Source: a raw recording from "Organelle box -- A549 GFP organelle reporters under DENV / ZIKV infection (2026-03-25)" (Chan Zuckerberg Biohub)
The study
Live A549 human lung adenocarcinoma cells, each well carrying one GFP-tagged organelle marker, are imaged in 3D every 6 h on a spinning-disk confocal, uninfected (two replicate wells) or infected with Dengue or Zika virus.

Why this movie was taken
It is one of 8 Zika fields (well D3) with the ACTB marker, alongside 6 Dengue fields (well C3) and 15 uninfected fields (wells A3, B3). It was not chosen for what it shows and may be uneventful. Left: GFP-tagged ACTB (actin cytoskeleton marker), a maximum projection that may not span the cells' whole depth, shown with gamma 0.7 and fixed contrast; the brightest parts can saturate. Right: label-free phase of the same field, one plane, reconstructed from brightfield. 0.353 µm per pixel. Only 4 frames, at 0, 6, 12 and 18 h after the first; filming began a few hours after virus was added, exact delay and dose not given. No channel reports which cells are infected. Cells can move, divide or detach unseen between frames. Bleaching, drift and focus are not corrected. Fields of one well may overlap and are not independent replicates.

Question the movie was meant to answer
Do the GFP-ACTB signal, cell shape, cell number or phase appearance change over 18 h in a Zika-exposed well, and how does this compare with uninfected and Dengue fields?

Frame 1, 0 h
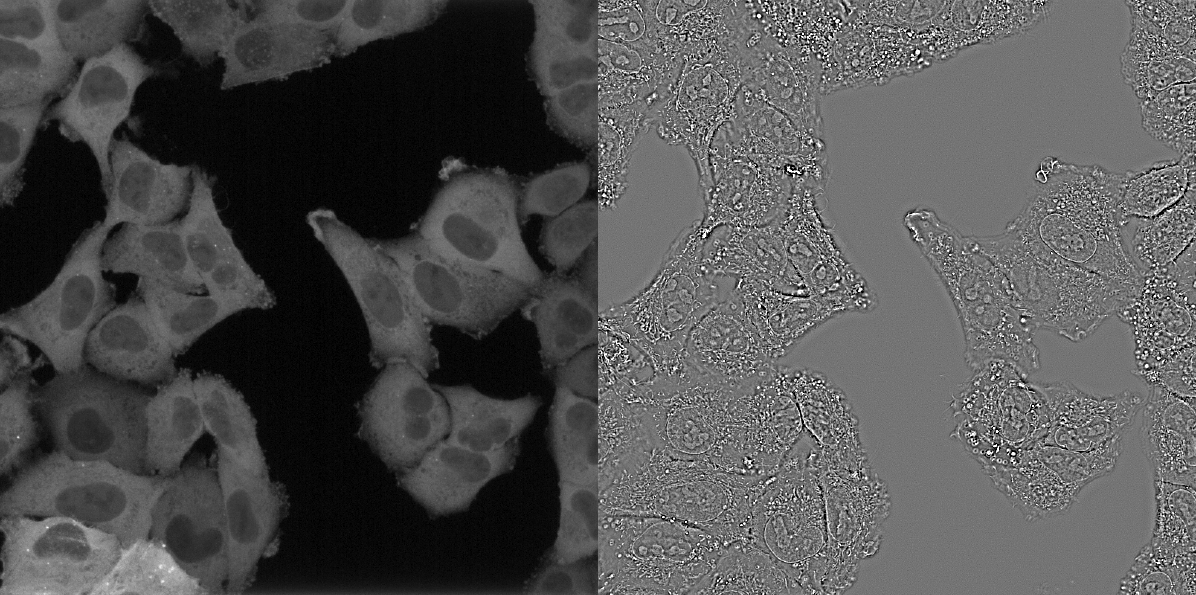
These A549 lung carcinoma cells grow as flat, adherent epithelial islands, and GFP-ACTB reports both their soluble actin monomers and their filaments. Actin normally cycles between these pools: polymerisation pushes out lamellipodia and ruffles, while myosin-loaded bundles hold cell shape and adhesion. Here the label is mostly a smooth cytoplasmic haze with few resolvable stress fibres, so much of the tagged actin is probably monomeric or in fine meshwork, although projection can bury thin filaments. Nuclei are dimmer, consistent with the active export of actin known from other cells. Filament-rich structures show mainly at free margins, as small spiky or ruffled edges and a bright cap on the tip of an elongated cell reaching into the central gap. Two much brighter neighbours at the lower left probably express more of the tagged protein.

Zika replicates on ER membranes and, in other work, rearranges the cytoskeleton and can cause vacuolation and death, often a day or more after infection. The experiment asks whether such changes emerge here. For now the cells look healthy: spread, attached, with clear nuclei and nucleoli and granular cytoplasm in phase, and no widespread rounding. A few have lobed or paired nuclei, not unusual in this cancer line. Nothing identifies which cells are infected.

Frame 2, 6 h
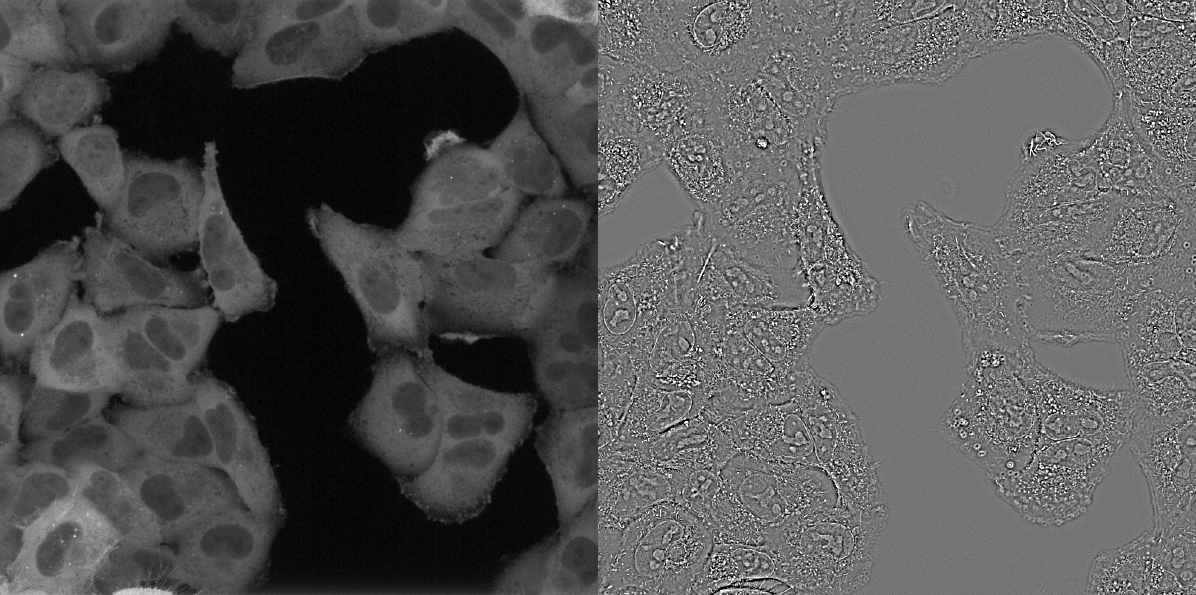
The epithelial islands are still motile and remodelling their contacts. Cells now link the upper and right-hand islands around a smooth, concave free margin. Spreading or immigration could explain this, and a contractile actin cable may be tensioning such edges, though only a few thin bright rims hint at one. At the left island's border, a cell with two unequal nuclei has narrowed into a spindle, keeping a ruffled foot toward the gap and drawing out a thin process behind; traction and partial loss of neighbour contact would produce this. The elongated cell opposite has barely advanced and its actin cap has faded, while the ruffle on its neighbour has enlarged, so protrusion is fluctuating cell by cell.

Phase shows cells in the dark area above the spindle cell, as it did at 0 h, so some cells carry little or no GFP-ACTB; actin darkness alone does not mean open space.

A very bright cell, cut by the lower border, now has a smooth, arched, thick outline with fine fibres radiating from it. This is the look of a cell rounding up for mitosis on its retraction fibres, probably one of the two strongly labelled cells already there; its chromosomes are out of view, so division is not proven. Most cells remain spread, with no general collapse or vacuolation attributable to Zika.

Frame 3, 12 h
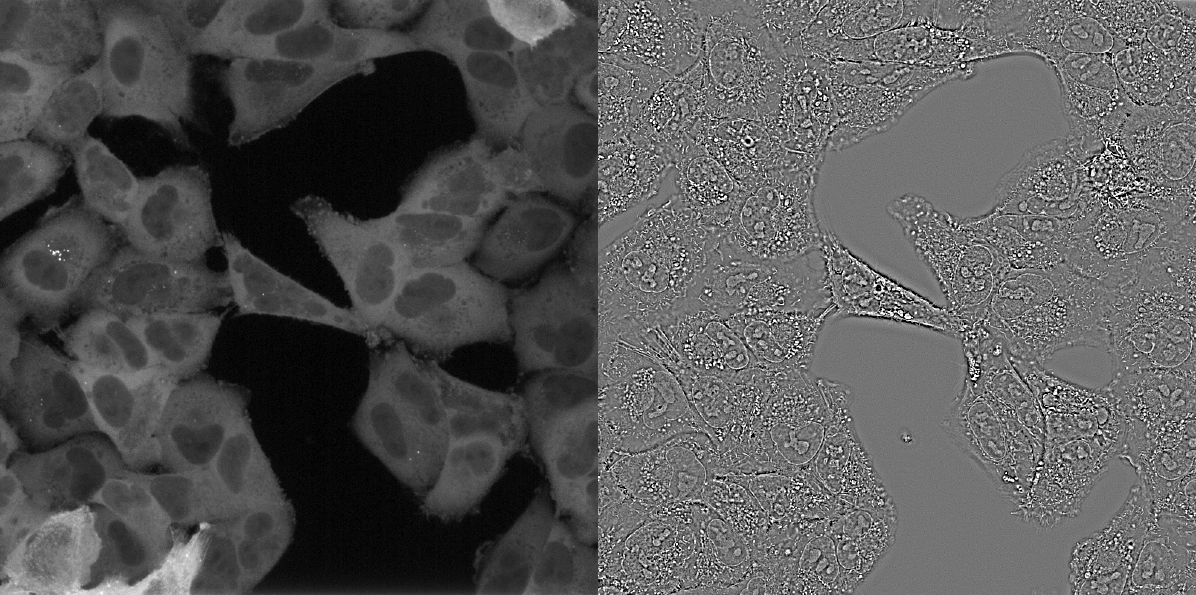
The two islands are now joined across the gap by one stretched cell, probably the former spindle cell, which would have advanced its ruffled foot until it met the cells opposite. Its straight to slightly concave sides, taut strands back to the left island and dark, sharp outline in phase suggest a thick cell under actomyosin tension between two anchorages. It contains several domains with less GFP-ACTB. Phase shows nucleoli in the largest, but the smaller ones hold granules instead, so they are probably organelle-filled cytoplasm that excludes actin rather than extra nuclei.

Similar granular, actin-poor patches now sit beside the nucleus in other cells, clearest in a left-island pair where one was faint at 6 h. In other cell types, Zika gathers the ER into perinuclear replication compartments that multiply from about 16 h after infection (PMC10754076), so these could be such compartments; an ordinary Golgi or organelle cluster could look alike, and no ER or viral marker is present.

The elongated cell opposite keeps its protrusion, now with actin spots at the tip, while its neighbour's bright ruffle has gone. Close to that neighbour, phase shows a new coarse, dark granular mass over lumpy GFP-ACTB, perhaps a dying cell or its debris. In one left-island cell, bright puncta cluster beside the nucleus; they could be actin on vesicles, aggregated tagged protein or autofluorescent lysosomes. Most cells remain spread, without widespread cytopathic change.

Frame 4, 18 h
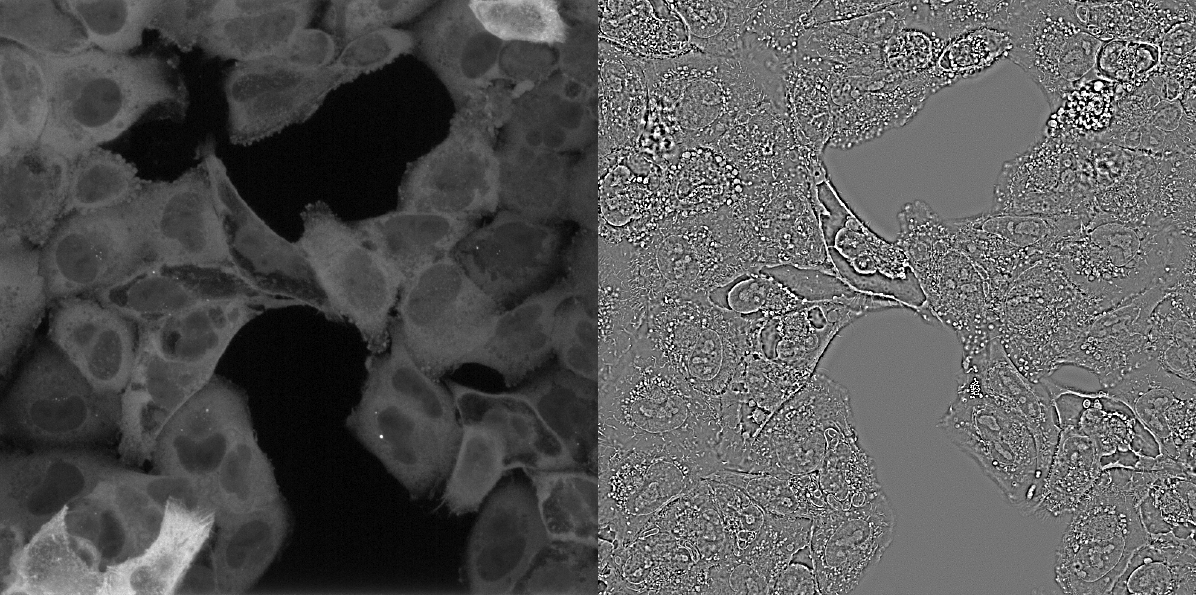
Several cells are now accumulating large, fluid-looking compartments, a change that fits a Zika effect. In the bridging cell, its left-island neighbours and a few cells in the lower right island, GFP-ACTB is excluded from broad areas beside the nucleus, where it falls below the nuclear level. In phase these areas are smooth, granule-free and sharply bounded, the longest about 30 µm, with the granular cytoplasm and nucleus pressed into an island or thin rims and one nucleus apparently indented. In other cells, Zika swells ER-derived vacuoles and can cause paraptosis-like death (PMC6971992, PMC7508361); that is plausible here, but macropinosomes, swollen endosomes or stress unrelated to infection could look alike.

Other cells change differently. Two neighbours in the upper left are studded with round surface blebs, showing cortex detaching from the membrane under pressure, and small cells at the upper margin have drawn up into thick, dark-edged bodies. The granular mass in the upper part of the right island, first seen at 12 h, has become a heap of refractile vesicles over beaded GFP-ACTB, probably a cell breaking up; another lies in the upper left. Early cell death would explain these, although blebbing alone can be reversible.

The free margin beside the bridge is taut and concave, probably under actomyosin tension. The perinuclear puncta have mostly faded, so they were transient. Most cells stay spread and attached.

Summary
A549 cells hold their flat epithelial shape by cycling actin between soluble monomers and filaments, which drive protrusion and, with myosin, bear tension. At 0 h, GFP-ACTB was mostly a diffuse cytoplasmic haze with dimmer nuclei, and filament-rich ruffles and spikes showed mainly at free margins. By 6 h, cells linked the upper and right-hand islands around a concave margin, a left-island cell had narrowed into a spindle, and a strongly labelled cell had rounded up, probably for mitosis. By 12 h, a stretched cell, probably the spindle cell, bridged the central gap; granular, actin-poor patches sat beside the nuclei of several cells, and a first coarse granular mass, perhaps a dying cell, appeared in the right island. At 18 h, the bridging cell, its left-island neighbours and some lower-right cells contained large, smooth areas, up to about 30 µm long, that excluded GFP-ACTB and crowded the cytoplasm into rims. These are probably fluid-filled vacuoles. Elsewhere a few cells were blebbing, contracted or apparently breaking up. Most other cells stayed spread and attached. The 6 h gaps leave cell identities and the route of each change uncertain.

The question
Largely, for shape and phase appearance. A minority of cells vacuolate, bleb or contract by 18 h. A second Zika field from the same well shows vacuolated cells from 12 h, with blebbing and disintegrating cells by 18 h. Three uninfected fields from two wells show no comparable large vacuoles; they contain occasional dark-edged or debris-like bodies, and cells in metaphase at 18 h in two of them. One Dengue field shows a foamy body and some granular or blebbed cells, and a cell in mitosis, but no comparable large vacuoles. Coarse phase texture rises about a third from 0 to 18 h in both Zika fields and about a tenth in the Dengue field, and falls slightly in the uninfected ones; focus may contribute. Cells were not counted. Cell-covered area grew from about 70% to 87% of this field and grew in every other field too, so there is no collapse, but division, spreading and immigration cannot be separated. Typical GFP-ACTB haze fell by roughly a tenth here and little in the other Zika and Dengue fields, while uninfected fields ranged from slightly lower to slightly higher; this is too small to call an infection effect. No general filament rearrangement is evident. One Zika well, with no infection marker, makes this an association rather than proof.

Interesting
1. Vacuolated cells are partly clustered, around the bridge and in the lower right island. Local viral spread, shared mechanical stress or chance could explain this. The clustering is moderately clear; its cause is unknown. Staining for Zika envelope or dsRNA, with ER, endosome and dextran-uptake markers, would test infection and vacuole origin.

2. Actin-poor, granular juxtanuclear patches at 12 h came before large vacuoles in the bridging cell and near the left-island pair. They might be perinuclear ER replication compartments, which Zika and Dengue both form (PMC10754076), with swelling as a later step, or simply organelle clusters; occasional uninfected cells show something similar. The stretched bridging cell could also have swollen because of tension. This is a low-confidence guess. Imaging an ER marker every few minutes, then staining for dsRNA, with and without mild myosin inhibition, would establish order and cause.

3. GFP-ACTB level varies greatly: a few cells are very bright, others nearly dark, in uninfected wells as well. Expression differences are likely, but thickness or rounding may contribute, and high expression could alter actin behaviour. Total-actin and phalloidin staining, plus sorting by GFP level before infection, would separate these.

